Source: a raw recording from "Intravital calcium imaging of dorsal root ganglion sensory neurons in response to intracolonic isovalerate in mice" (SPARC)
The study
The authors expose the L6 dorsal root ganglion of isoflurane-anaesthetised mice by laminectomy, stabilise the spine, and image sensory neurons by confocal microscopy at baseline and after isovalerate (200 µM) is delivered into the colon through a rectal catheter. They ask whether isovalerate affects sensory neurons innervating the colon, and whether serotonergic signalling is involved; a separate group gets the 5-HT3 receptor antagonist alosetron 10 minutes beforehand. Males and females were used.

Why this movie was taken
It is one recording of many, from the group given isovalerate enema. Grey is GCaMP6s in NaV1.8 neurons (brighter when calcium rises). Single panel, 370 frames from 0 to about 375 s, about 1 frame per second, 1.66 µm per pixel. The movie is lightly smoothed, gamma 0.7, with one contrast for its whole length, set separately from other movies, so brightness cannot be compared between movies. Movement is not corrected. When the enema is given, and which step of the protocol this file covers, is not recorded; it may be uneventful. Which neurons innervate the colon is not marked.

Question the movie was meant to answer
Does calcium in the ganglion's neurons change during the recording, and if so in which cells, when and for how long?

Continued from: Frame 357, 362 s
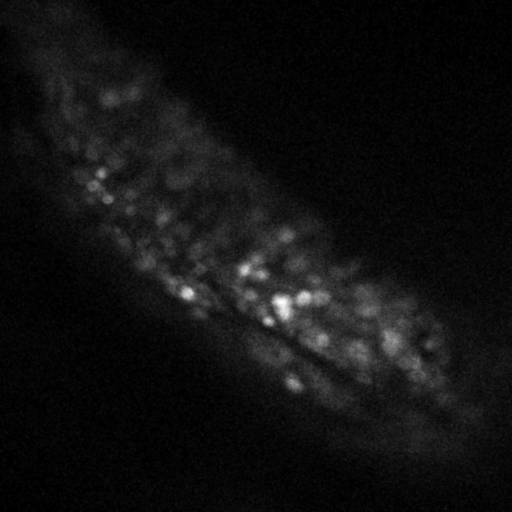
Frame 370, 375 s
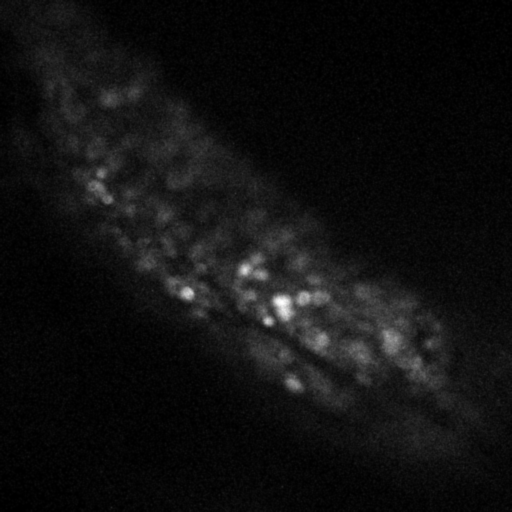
The shared event has subsided by the end of the recording, but a few neurons keep calcium raised. The soma touching the bright pair drops markedly by 364 s, then fluctuates above its resting level and rises again at 375 s, so it has not recovered some 24 s after its onset at 351 s. The cell beside it peaks near 363 s and also stays partly raised to the end. Repeated weak firing would hold calcium up in this way. The small soma near the dimmer end declines from its 347 s onset but fluctuates and is still raised, and a neighbour beside it shows a new rise at 363–366 s and climbs again from 370 s. The burster between the cluster and the edge dims by 364–365 s and is nearly lost by 367 s, completing another short burst. The pair and cluster stay constant, which supports separate calcium changes in each cell.

Over the whole movie, a minority of neurons fires in repeated, mostly brief bursts while most stay steady, and the largest joint activation comes near the end. That fits ongoing afferent activity with at least one shared input; without the enema time or colon labelling, an isovalerate effect can be neither shown nor excluded.

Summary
Sensory neurons in the L6 ganglion admit calcium through voltage-gated channels when they fire, then pump and buffer it away. GCaMP6s reports this as a fast rise and slower fall in each soma. Most NaV1.8 neurons show no bursts in 375 s. The very bright central pair and some other very bright cells only fade slowly, from bleaching or settling calcium.

A minority fires in repeated bursts. The soma between the bright pair and the edge gives a large transient at 103–120 s (peak 106–108 s), with many smaller ones, notably near 218, 252, 296 and 315 s. A different soma, between the cluster and the edge, fires briefly at about 3, 26, 37, 54, 72, 116, 175, 258, 294, 325 and 361 s. A small soma toward the dimmer end bursts at 128, 134, 146, 170 and 240 s. A dim soma near the opposite end rises about every 32 s throughout.

Two events are shared. About nine neurons rise within seconds at 247–248 s, and at least a dozen at 346–352 s, the main event of the recording. In its wake the soma touching the bright pair fires strongly from 351 s, and a few cells are still raised at 375 s.

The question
Partly answered. Calcium changes in a minority of neurons, mostly for a few seconds to about 15 s; a few cells stay raised from about 350 s to the end. Counted evenly over the whole movie, burst onsets run at about 30 per minute until 240 s and nearly 50 per minute afterward, mainly because of the two shared events. Both exceed what shuffled timing gives, whereas the group at 311–313 s does not. Movement is at most about 2.5 µm and static cells keep their sharpness, so focus does not explain the main changes. Another recording of the same ganglion, whose place in the protocol is unknown, also has recurrent bursters and a run of bursts in several of the same cells within about 20 s. Whether isovalerate caused any of it is not answered: enema time and colon innervation are unknown.

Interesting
1. One soma fires about every 32 s, far more regularly than the others, and the same spot shows similar intervals through much of the other recording. It may follow a rhythmically contracting pelvic organ or an intrinsic oscillation. High confidence in the rhythm, low in the cause. Test by recording colonic and bladder pressure during imaging, then blocking gut motility.

2. At 346–352 s neurons up to about 700 µm apart are recruited, no more clustered than the active cells in general. This favours a shared peripheral input or nerve movement over local spread. Two cells near the dimmer end also fire together at 248, 257, 313 and 337–339 s, so they may share a target. Moderate confidence. Test with retrograde tracing from the colon and bladder, and timed enema and vehicle controls.

3. The cell touching the bright pair fires from 351 s and its neighbour from 358 s. Cross-excitation through glia or released ATP is possible but weakly supported: the neighbour stayed silent during the first cell's bursts at 258–275 and 321–330 s, and in young adult mice none of 148 neurons injected with dye was coupled to other cells (PMC9916822). Low confidence. Test by correlating neighbours against distance, then blocking gap junctions or P2X receptors.

